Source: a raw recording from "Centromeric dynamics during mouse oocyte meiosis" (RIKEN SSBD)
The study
Confocal time-lapses of mouse oocytes in meiosis, concerned with SUMO, PIAS ligases (SUMO ligases), Sgo2 and PP2A at centromeres, and with centromeric cohesion. Nobody chose this recording for what it shows, so it may be uneventful.

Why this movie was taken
It is one of several oocytes expressing mNeonGreen-PIAS(dn)-Rec8f(nc)-CENP-C, dominant-negative PIAS tethered to kinetochores through what is, by its name, a non-cleavable Rec8 fragment; a parallel set carries the cleavable fragment. Rec8 is the meiotic cohesin subunit that separase cuts. Left panel: green is the mNeonGreen fusion, magenta is H2B-mCherry (chromosomes), in a maximum projection of 10 planes 2.6 µm apart. Right panel: transmitted light, middle plane only. 0.119 µm per pixel, 30 µm field; 145 frames about 5.58 min apart, 0 to 803.2 min. The meiotic stage at the first frame is not recorded. Whole-field jumps are probably the microscope re-centring. Images are smoothed, gamma 0.8, with one fixed contrast per channel, so weak green may be mostly background. Bleaching is uncorrected; 8 frames are missing and black. Depth is lost in the projection.

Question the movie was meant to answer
How do the chromosomes behave over time in an oocyte carrying this fusion, and where and when is the green signal detectable on them?

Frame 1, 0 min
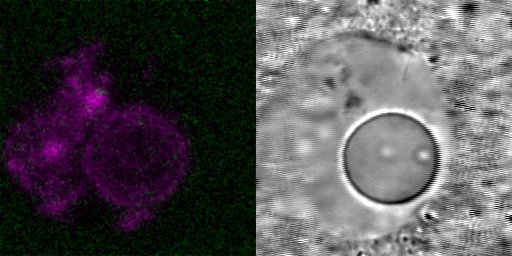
This is a mouse oocyte still arrested in prophase of meiosis I, because its nucleus, the germinal vesicle, is intact: transmitted light shows smooth nucleoplasm against granular cytoplasm, enclosing a dense nucleolus about 11 µm wide. H2B-mCherry shows uncondensed chromatin wrapped around that nucleolus, with further strands and a second, fainter loop beside it, perhaps around another nucleolus outside the middle plane. Such perinucleolar chromatin is typical of fully grown oocytes nearing competence to resume meiosis. The brightest clumps are probably chromocentres, where pericentromeric heterochromatin of several chromosomes clusters.

Normally, Cdk1 activation dissolves the envelope, chromosomes condense as bivalents, and a spindle aligns them. Separase then cuts Rec8 on chromosome arms, parting homologues, while Sgo2–PP2A protects centromeric Rec8 so that sister chromatids stay paired until meiosis II. The fusion uses CENP-C to bring dominant-negative PIAS to kinetochores, probably to disturb local SUMOylation; the non-cleavable Rec8 linker should keep it there even where separase is active.

The mNeonGreen fusion is not detectable on chromatin: the brightest specks in the nucleus are no stronger than scattered noise outside it. Its signal is instead lower in the nucleus than in the surrounding cytoplasm, by roughly half, so most of the fusion is probably kept outside the envelope, although some of the cytoplasmic signal may be autofluorescence.

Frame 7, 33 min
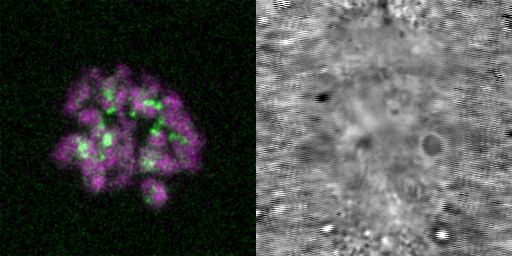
The oocyte has resumed meiosis. Its germinal vesicle breaks down between 17 and 22 min, when the smooth nucleoplasm loses its border with the granular cytoplasm. Disassembly began before that: by 17 min the nucleolus had shrunk from about 11 to 7 µm and the nuclear outline had buckled, and now only a dense body about 2.5 µm wide is left, probably a nucleolar remnant. Rising Cdk1 activity probably drives all of this, along with chromatin condensation. The perinucleolar loops have collapsed into compact chromosome masses around a hollow, too crowded to resolve as individual bivalents.

The mNeonGreen fusion becomes clearly detectable at 22 min and brightens through 33 min, as discrete foci, many on chromosome edges facing the hollow as expected for centromeres, and as a weaker coat over the chromatin. At 0 and 11 min its signal was lower inside the nucleus than in the cytoplasm, and it appears on chromosomes only when the border goes. Loss of the envelope is therefore the likeliest trigger, letting cytoplasmic fusion reach them, though Cdk1-enhanced CENP-C binding, continued translation or chromatin compaction could contribute. Inward-facing centromeres may reflect early microtubule capture, but the spindle is unlabelled.

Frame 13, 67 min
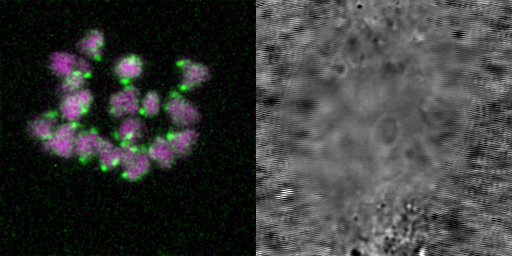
The bivalents have condensed into separate, compact bodies and are rearranging, as expected in early prometaphase I. Individual chromosome masses emerge mainly between 39 and 45 min, and by 67 min many of them form a curved band about 20 µm across, with a few still inside it. In other mouse oocytes, bivalents spread over a growing ball of microtubules and form a prometaphase belt before stable biorientation; this arc probably reflects that process. The smooth, granule-poor region around them fits an assembling spindle, although microtubules are unlabelled. The nucleolar remnant fades by 45–50 min.

The fusion now forms sharper foci at chromosome tips, some protruding beyond the H2B-mCherry mass, which strengthens their centromeric identity and suggests pulling by microtubules. Along the band, foci lie on both its inner and outer sides, so the earlier inward bias has weakened; some homologous centromeres may be turning toward opposite poles. Weaker signal also coats chromosome bodies, possibly fusion bound to chromatin away from centromeres.

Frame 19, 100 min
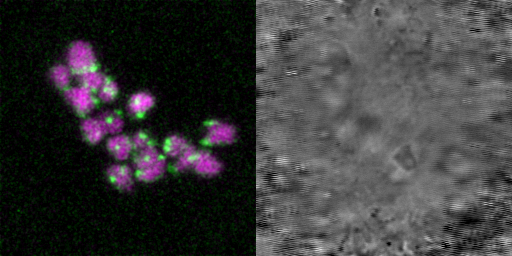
The oocyte remains in prometaphase I, and its bivalents are gathering into a narrower band without yet aligning on a metaphase plate. The open arc closes up as interior bivalents join it between about 84 and 100 min, leaving a bent chain still about 20 µm long and one bivalent in the crook. The group at one end clumps by 78 min, then loosens by 89 min, so the bivalents are still being moved about. Microtubule forces probably gather them into the prometaphase belt, although rotation of a ring seen in projection could contribute.

Centromeres, marked by the fusion, face mainly into the arc through 95 min. In the isolated bivalent and the one at the end of the chain, two foci lie on the same side, which suggests homologous centromeres not yet pulled apart. This weakens my earlier suggestion that homologues were turning toward opposite poles. The foci stay as bright as at 67 min, while the coat on chromosome bodies loses roughly a quarter of its strength relative to H2B-mCherry. Bleaching alone would dim both, so the fusion is probably leaving chromosome arms while holding at centromeres; compaction, which raises the H2B-mCherry signal, may add to the change.

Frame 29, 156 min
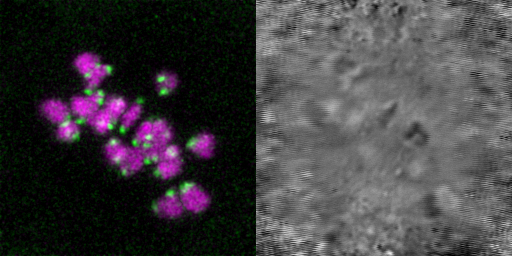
The oocyte is still in prometaphase I, and its bivalents keep being rearranged without settling on a metaphase plate. The chain breaks into separated groups by 112–128 min, regathers into a diagonal band by 139–145 min, then loosens again with several bivalents outside it. The gathering I described at 100 min was therefore not steady progress toward alignment. Unstable microtubule attachments and a spindle that is still organising probably drive this, although turning of the whole group could alter the projection.

Centromeres, marked by the fusion, now suggest mixed attachment states. One slender bivalent in the band at 156 min has foci at opposite ends, across the band, as expected if its homologues are pulled toward opposite poles. The outlying bivalents instead carry their foci mostly on the side facing the group, so they are probably not bioriented. The fusion stays concentrated at centromeres, with a faint coat on chromosome bodies, and no homologues separate.

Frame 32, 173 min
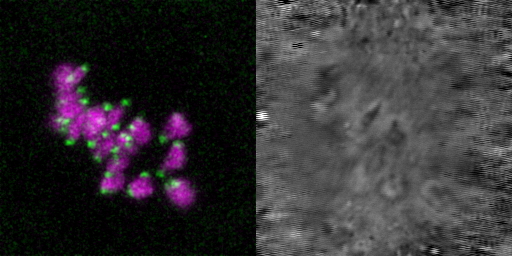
The oocyte is still in prometaphase I, with more bivalents now apparently under tension across the band but no complete metaphase plate. By 167 min the bivalents form a looser, looped chain; by 173 min many regather into a diagonal band, leaving several along one side. This fits repeated capture and release by spindle microtubules, although turning of the group could also alter the projection.

The fusion marks centromeres along both flanks of the band. The slender bivalent across it again has foci at opposite ends, and a matching dark rod in transmitted light persists throughout, so this bivalent has probably stayed bioriented while neighbours moved. Faint streaks parallel to it may be spindle fibres. Outside the band, one bivalent tapers toward a protruding focus, with another focus at its opposite end: opposing pulls may stretch it before it aligns. Other outliers keep foci on group-facing sides, suggesting incomplete biorientation. Homologues remain joined, and the fusion stays centromeric.

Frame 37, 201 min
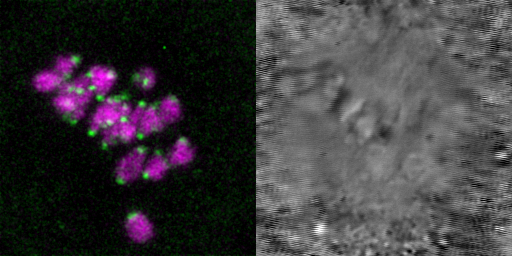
The oocyte is still in prometaphase I, but more of its bivalents now appear bioriented along one shared axis. By 184 min, several that had trailed beside the band elongate parallel to those within it, with the fusion's foci at opposite ends. Three such bivalents next to the band keep roughly this orientation at 201 min. Faint streaks in transmitted light run the same way, so a bipolar spindle is probably pulling homologues toward opposite poles across the band.

Congression remains incomplete. One bivalent sits apart by about 6 µm at 184 min, then apparently rejoins the group by 195 min. Another leaves the opposite end of the band between 190 and 195 min and is now about 7 µm from its nearest neighbour. While isolated, both carry their foci on one side, mostly facing the group, suggesting they lack stable opposing attachments. Biorientation is therefore spreading before a full plate forms. Homologues remain joined, and the fusion stays concentrated at centromeres.

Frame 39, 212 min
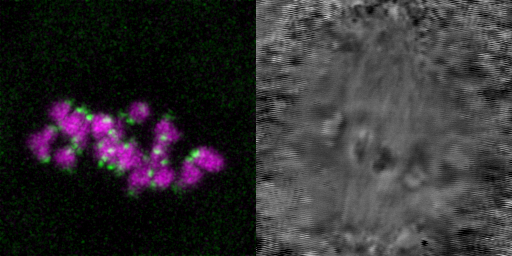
The oocyte is still in prometaphase I, and its spindle now seems to turn as a unit with the bivalents. Fibre-like streaks in transmitted light are clearest yet, and between 206 and 212 min they swing from oblique to nearly lengthwise as the chromosome band rotates the same way by roughly 20–25°. This supports a bipolar spindle lying across the band, and whole-group turning probably explains some of the rearrangements I noted earlier.

Congression continues on top of that rotation. The bivalent isolated by about 7 µm at 201 min reaches the band's end by 206 min, its fusion-marked centromeres leading, as expected if kinetochores pull it in. At the opposite end, another bivalent lies outside at 206 min with its foci facing away from the band; probably the same one sits closer at 212 min with foci toward the group, suggesting changing attachments. The bivalent above the band still carries its foci on one side, so biorientation remains incomplete, and homologues remain joined.

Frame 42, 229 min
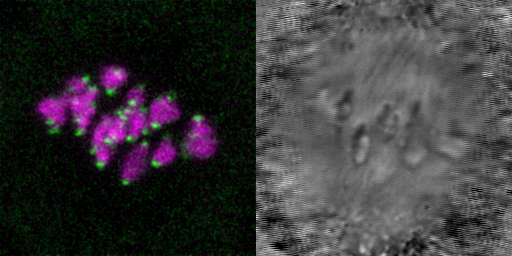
The oocyte is still in prometaphase I, but biorientation has spread to many more bivalents, even though they are not level at one plate. By 229 min, the crowded group has opened into distinct bivalents lying side by side, several drawn out along a shared oblique axis. The clearest is about 5 µm long, with the fusion's foci at opposite tips. Fibre-like streaks in transmitted light have swung back from nearly lengthwise to roughly this same angle, so the spindle axis has probably turned again, with the bivalents following.

The bivalents remain staggered by several micrometres along that axis, suggesting that homologues can be under opposing tension before their pulls balance at the equator. The bivalent at one end of the band, whose foci faced the group, now has foci nearer opposite ends and may be reorienting. Another, probably beside the band at 223 min, lies outside it by 229 min, with one clear focus facing the group and a weaker spot on its far side. Homologues remain joined, and the fusion stays centromeric.

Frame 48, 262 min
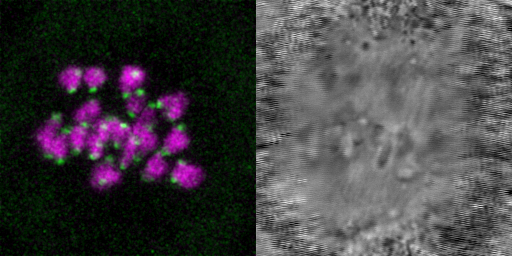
The oocyte is still in prometaphase I, and its bivalents disperse again along the probable spindle axis instead of settling at the equator. After drawing in to about 12 µm along that axis at 234 min, the group reaches about 16 µm by 257 min. A crowded central band persists until then, with the fusion's foci on both flanks, but loosens by 262 min. Fibre-like streaks now run nearly lengthwise again, so spindle turning may contribute.

Three bivalents now lie in a row beyond the group, mostly with foci facing it. Another appears outside by 257 min, and its foci protrude toward the group at 262 min. Pulling from the far pole or kinetochore-led transport could produce this orientation; polar wind on the arms may also help. The spread of biorientation I described at 229 min was therefore not lasting for all bivalents.

Some small bodies show only one clear focus, but overlap prevents distinguishing univalents from tilted bivalents, and I see no homologue pair clearly separate. The fusion stays centromeric.

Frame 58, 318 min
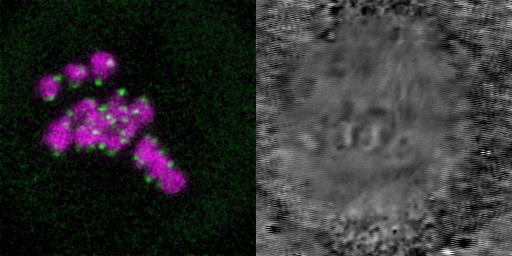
The oocyte remains in prometaphase I about 5 h after envelope breakdown, but most of its bivalents have now gathered into a compact, plate-like band. Those strewn along the probable spindle axis at 262 min draw in through 290 min, including one beside the band that merges by 301 min. The band is then about 5 µm thick, with the fusion's foci along both flanks, so opposing pulls on homologues are probably becoming better balanced. A small bivalent at its edge still stretches out at 307 min, led by its focus.

Alignment is not complete. The three bivalents beyond the group stay out throughout, probably towards one pole. Each now often shows a second focus on its body besides the group-facing one, and the largest tapers towards the group at 301 min, suggesting tension without successful congression. At the other end, a row briefly joins the band at 301 min, then separates as an oblique rod. By 318 min the band looks thicker, with foci scattered across it, through tilting or loosening. No homologues separate, and the fusion stays centromeric.

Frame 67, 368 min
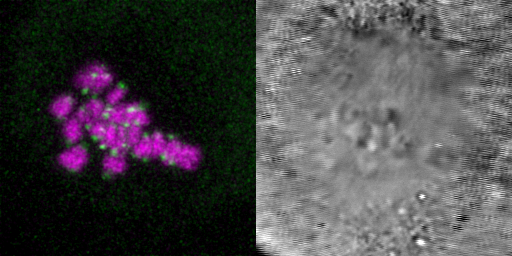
The oocyte is still in prometaphase I, and the plate-like band comes apart again, so the gathering I described at 318 min was not lasting alignment. By 346 min its bivalents splay out, and at 368 min the group spans about 13 by 18 µm, with one bivalent detached below the band by 357 min and another at its corner. Kinetochore attachments are probably still being lost and remade, though spindle tilting could also spread the group in projection.

Meanwhile, the three long-standing outliers move closer. Two come together by 324 min and overlap by 335 min, and the gap to the group nearly closes by 346 min, led by group-facing foci, as expected of kinetochore-led congression. The oblique rod at the other end also rejoins as a trailing chain.

The fusion still marks centromeres. A slender bivalent keeps a focus at its outward tip, suggesting poleward pulling. No homologues clearly separate; in other oocytes, such misalignment can help sustain checkpoint signalling, but that is not measured here.

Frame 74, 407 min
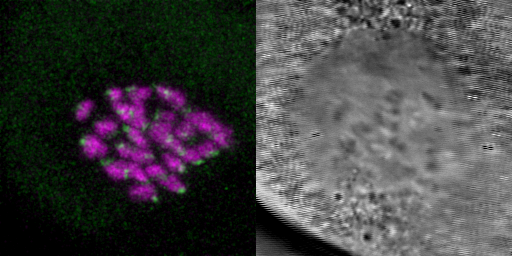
The oocyte appears to enter anaphase I, with homologues beginning to separate between 402 and 407 min, about 6.4 h after envelope breakdown. Thick, crowded bivalents give way within one interval to many smaller, slimmer bodies separated by gaps and mostly elongated along one oblique axis. Several at opposite ends of that axis carry the fusion's foci at their outward tips, as expected when centromeres lead and arms trail. Matching oblique rods appear in transmitted light. Separase has probably begun cutting Rec8 on the arms, though its activity is not measured here.

Anaphase begins without a full plate. At 374–379 min a body at the end of the trailing chain stands clear of the group, then rejoins by 385 min; the pair of former outliers stays on the opposite margin, and the group remains a broad wedge at 402 min. In other mouse oocytes, a few misaligned bivalents do not stop the first division (PMC3898714), so checkpoint signalling has probably fallen here despite them. The separating chromosomes stay scattered over about 19 by 14 µm, not yet in two sets, so lagging is possible. Whether sister chromatids remain paired cannot be resolved. The fusion remains centromeric as separation begins, but this does not test the non-cleavable linker: oocytes carrying the cleavable fragment also keep foci at the start of anaphase.

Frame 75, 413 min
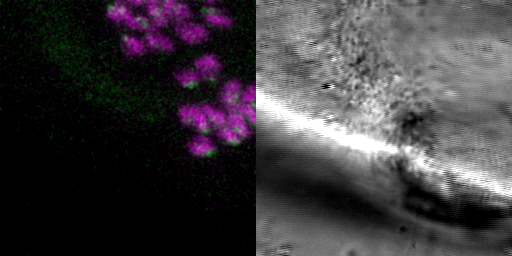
Anaphase I is now clearly under way, as the chromosomes scattered at 407 min have parted into two groups about 13 µm apart, centre to centre, within one interval. The oocyte appears shifted in the field and both groups run out of view, so the spacing is approximate and the sets cannot be counted. Spindle forces, now unopposed by arm cohesion, are probably pulling homologues apart, while spindle elongation drives one set outward: its nearest chromosome lies about 2 µm from the oocyte edge, against roughly 9 µm before. This set is probably bound for the first polar body, but no clear protrusion is visible.

Two chromosomes lie in the gap and seem to lag, as the earlier misalignment made likely; one carries the fusion's focus on the side facing the cortical set. In that set, several foci lie on the cortex-facing side, as expected when centromeres lead. The fusion thus persists at centromeres after homologues separate, but its foci have only about half the contrast they had at 402 min. Movement out of focus may contribute, and some fusion may be leaving. Oocytes with the cleavable fragment show a similar fall while keeping foci, so neither the persistence nor the loss can be put down to the linker. Sister pairing cannot be resolved.

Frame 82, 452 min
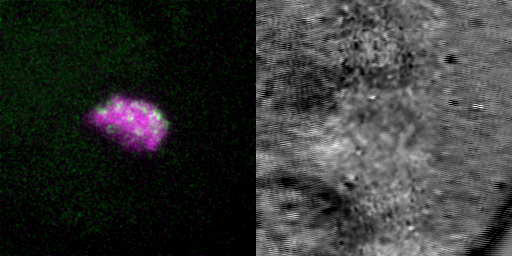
The oocyte moves from anaphase through telophase I towards interkinesis, the brief pause between divisions. At 418 min the two chromosome sets lie about 16 µm apart, and the gap is nearly clear. One chromosome still trails the cortical set by a few micrometres, so the laggards have mostly caught up. Several cortical chromosomes now lie beyond the oocyte edge in projection, as expected if a first polar body is forming.

After the field shifts at 424 min only one set remains visible, probably the one kept in the oocyte, though its identity is uncertain and polar body release cannot be confirmed. By 435 min its chromosomes pack into a continuous mass, about 10 by 7 µm at 452 min, from roughly 13 by 10 µm at 418 min. A transient drop in Cdk1 activity probably favours this clustering, and spindle-pole convergence may add to it.

The fusion's foci are weakest at 424–430 min, then sharpen again from 441 min, many along one convex flank. Meanwhile the fusion spreads over the whole packed chromatin: its coat roughly doubles relative to H2B-mCherry between 424 and 452 min, so packing alone does not explain it. Low Cdk1 activity may favour binding to chromatin beyond the centromeres; the same rise occurs in other oocytes of this set. Sister pairing remains unresolved.

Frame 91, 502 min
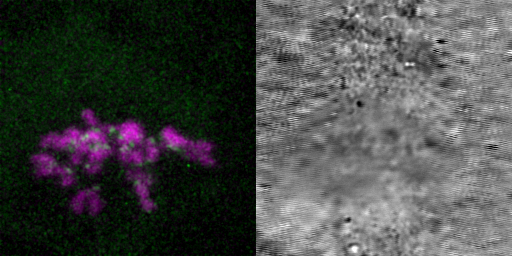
The chromosomes appear to leave their clustered interkinesis and enter prometaphase II, about 80–95 min after anaphase I began. This matches other mouse oocytes, where about 40 min of division and 40 min of interkinesis precede prometaphase II (PMC6680117). They stay packed through 480 min, with the fusion's foci mostly along one convex flank. The mass then loosens at 485 min, separate bodies emerge at 491 min, and by 502 min they spread over about 22 by 12 µm, from about 11 µm across at 480 min. Rising Cdk1 activity probably reverses the clustering while a reorganising spindle pulls chromosomes apart. A smooth, granule-poor zone around them fits spindle assembly. This behaviour makes the oocyte-retained set more likely, without proving it.

The fusion's coat over the packed chromatin stays strong through 480 min, then disappears with the clustering: relative to H2B-mCherry it halves by 491 min and falls to about a third by 502 min. The foci fade much less, so the fusion leaves chromosome arms but remains centromeric, as expected if mitotic-type Cdk1 activity restricts its binding.

One outlying chromosome has two lobes converging on the fusion's foci, which face the group. It resembles a dyad whose sister arms have opened while its centromeres remain joined. Two longer rods could be splayed dyads or overlapping chromosomes, so premature sister separation elsewhere cannot be excluded.

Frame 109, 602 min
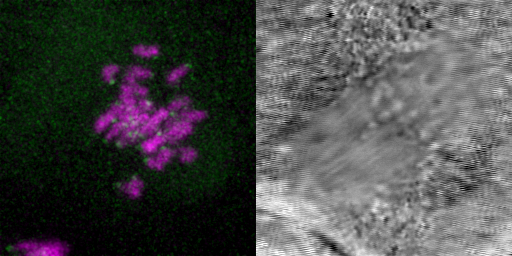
The oocyte is now in meiosis II, and its chromosomes approach a metaphase plate but do not hold it. The scattered group gathers from about 535 min into a diagonal band about 15 µm long at 552 min. Its rod-like chromosomes lie parallel to clear fibre-like streaks in a granule-poor zone, so a bipolar spindle has probably formed. One chromosome is already outside at 558 min. By 575 min four stand clear, on both polar sides, and at 580–586 min one lies 6–8 µm beyond the band's edge. By 602 min three or four are still apart, so alignment is loosening again, probably through unstable attachments. Some outliers look only about half the size of others: tilted or out-of-focus dyads and single chromatids that lost centromeric cohesion early are both possible.

A second chromosome set comes into view at 513 min, and by 524 min a curved cell boundary is seen between it and the followed set. This supports first polar body formation and identifies the followed set as the oocyte's own. No anaphase II is visible, as expected during arrest awaiting fertilisation.

The fusion still marks weak foci within the band and at its edges, so centromeric retention continues.

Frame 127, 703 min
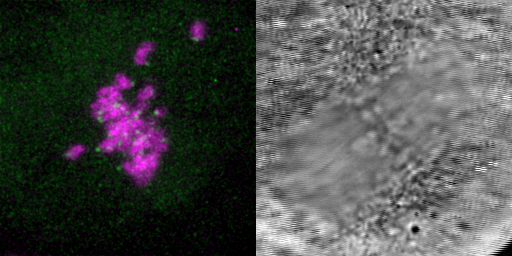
The oocyte stays in meiosis II and assembles its best metaphase plate so far, yet some chromosomes keep leaving it. The loosening I noted at 602 min reverses: by 619 min most chromosomes form parallel rods across a band, which tightens by 636 min. At 653 min several stand apart on both sides, probably towards both poles; by 686 min only one is clearly isolated, about 6 µm away. Three are detached again at 703 min, the farthest roughly 9 µm from the group. Streaked, granule-poor regions flank the band, supporting a persistent bipolar spindle, so attachment or cohesion faults are likelier than spindle collapse.

Several small outliers show a single focus of the fusion. Chromatids separated early would lack a sister pulling oppositely and could wander like this, but tilted dyads remain possible.

The fusion persists as weak foci within and along the band. No anaphase II occurs, consistent with continuing arrest.

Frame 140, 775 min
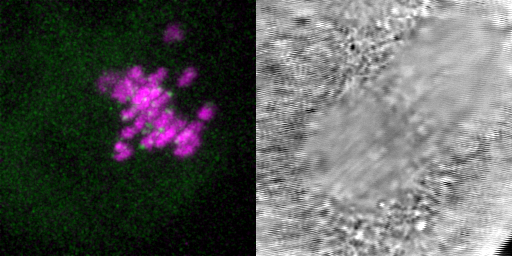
The oocyte remains in meiosis II with its plate still forming and loosening, and the chromosomes leaving it turn up on alternate sides. Two lie towards one pole at 714 min and two towards the opposite pole at 725 min. One then moves out on the first side, from about 4 to 8 µm beyond the band's edge between 731 and 736 min, and stays far out through 747 min, while another stands on the opposite side at 742 min. At 759 min none is detached, the closest this interval comes to a plate, yet by 775 min at least three stand out again. Individual chromosomes cannot be tracked over these gaps, and one could have left the imaged volume at 725 min. The pattern still fits poorly balanced kinetochore attachments, probably including single chromatids switching poles, although tilted dyads remain possible. In other mouse oocytes, prometaphase II takes about 70 min and attachments then stay stable (PMC6680117); here alignment has stayed unstable for more than 4 h.

The spindle itself appears stable: streaked, granule-poor zones persist on both sides, so general collapse remains unlikely. Most chromosomes form rods along its axis.

The fusion still marks weak foci within the band and on both flanks, plainest at 736 min, suggesting many sisters remain under opposing tension. No anaphase II separation occurs.

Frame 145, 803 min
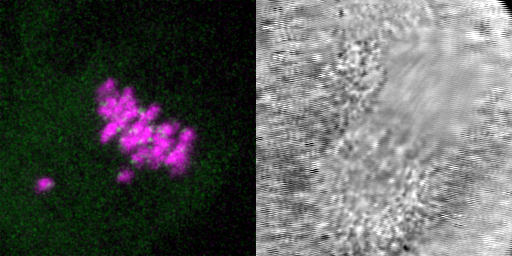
The oocyte ends the recording still in meiosis II, with its plate re-forming while a chromosome drifts far towards one pole. Parallel rods regather from 781 min, and by 803 min most form a band about 14 by 6 µm. An outlier on one polar side approaches from 775 min and apparently joins the band's end by 798 min, as congression would produce. On the opposite side, a small chromosome stands apart at 792 min, and what is probably the same one lies about 8–9 µm away by 798–803 min. Strong one-sided pulling fits a single chromatid or a wrongly attached dyad; the images cannot decide.

Streaks persist on one side, but the other smooth zone turns granular by 803 min, so the spindle has probably tilted out of the middle plane; partial shrinkage is possible.

The fusion still marks weak foci within and beside the band, so it stays centromeric long after anaphase I. No anaphase II occurs, and premature sister separation remains unproven.

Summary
This oocyte begins in prophase I arrest, its chromatin wrapped around nucleoli inside an intact germinal vesicle. The vesicle breaks down at 17–22 min, probably through rising Cdk1 activity, and bivalents condense into separate bodies by 67 min. In prometaphase I, spindle forces probably capture, stretch and turn them: some bivalents have centromeres at opposite ends from about 156–173 min. The bivalents repeatedly gather and disperse, and even the plate-like band near 301–318 min leaves several outside.

Homologues begin separating at 402–407 min, as expected if separase cuts arm Rec8, and form two sets by 413 min. The followed set packs together through interkinesis (435–480 min), then loosens at 485–502 min as the oocyte enters meiosis II. A second set, in view from 513 min and across a cell boundary by 524 min, supports polar body formation. The meiosis II plate forms and loosens until 803 min, with no anaphase II, as expected without fertilisation. Spindle, Cdk1 and separase were not labelled.

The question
The movie answers this partly. Chromosome behaviour is clear in outline: unstable congression (67–402 min), homologue separation (407–418 min), and an unstable meiosis II plate (552–803 min). The fusion is not detectable on chromatin at 0–11 min, when its signal is lower in the nucleus than in the cytoplasm. It is clear on chromosomes from 22 min. Centromeric foci are strongest at about 73–156 min, dim slowly through prometaphase I, lose about half their contrast across anaphase, and stay weak but steady in meiosis II (502–803 min). A coat on chromosome bodies behaves differently: strong at 45–73 min, faint by about 290 min, back over the packed chromatin at 441–480 min, and mostly gone by 496–502 min. Persistence cannot be credited to the non-cleavable linker, because a parallel oocyte with the cleavable fragment also keeps foci through anaphase I and shows them in meiosis II. All oocytes compared carry dominant-negative PIAS, so no behaviour can be assigned to it; sister cohesion is also unresolved.

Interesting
1. Anaphase I begins without a full plate (402–407 min), about 6.4 h after envelope breakdown, with two apparent laggards at 413 min. Elsewhere congression in mouse meiosis I takes about 4 h (PMC6680117), and a few misaligned bivalents do not stop division (PMC3898714). I am confident of the misalignment, less so of the cause. Mad2 and securin reporters, with matched controls, would test this.

2. Small chromosomes repeatedly leave the meiosis II plate (558–803 min), some with one visible focus; at least one is detached in 36 of 47 frames measured from 530 min. Normally, alignment takes about 70 min and is then stable (PMC6680117). They could be chromatids separated early or poorly attached dyads. Two other oocytes with the same fusion showed detachment in 5 of 48 and 39 of 81 frames, and one with the cleavable fragment in 18 of 33, so this varies between oocytes. Confidence in early separation is low. Finer z-sampling, chromosome spreads with centromere counts, and Sgo2 and Rec8 staining would decide.

3. The coat and the foci change separately. The coat fades in prometaphase I while foci hold, and it returns when Cdk1 is probably low, so bleaching cannot explain it; Cdk1-dependent restriction to centromeres is a guess. The loss of focus contrast at anaphase could reflect turnover, focus or splitting of the kinetochore pool. I am confident of the changes, not of the causes. A Cdk1 reporter, FRAP and a centromere marker independent of CENP-C binding would separate these.

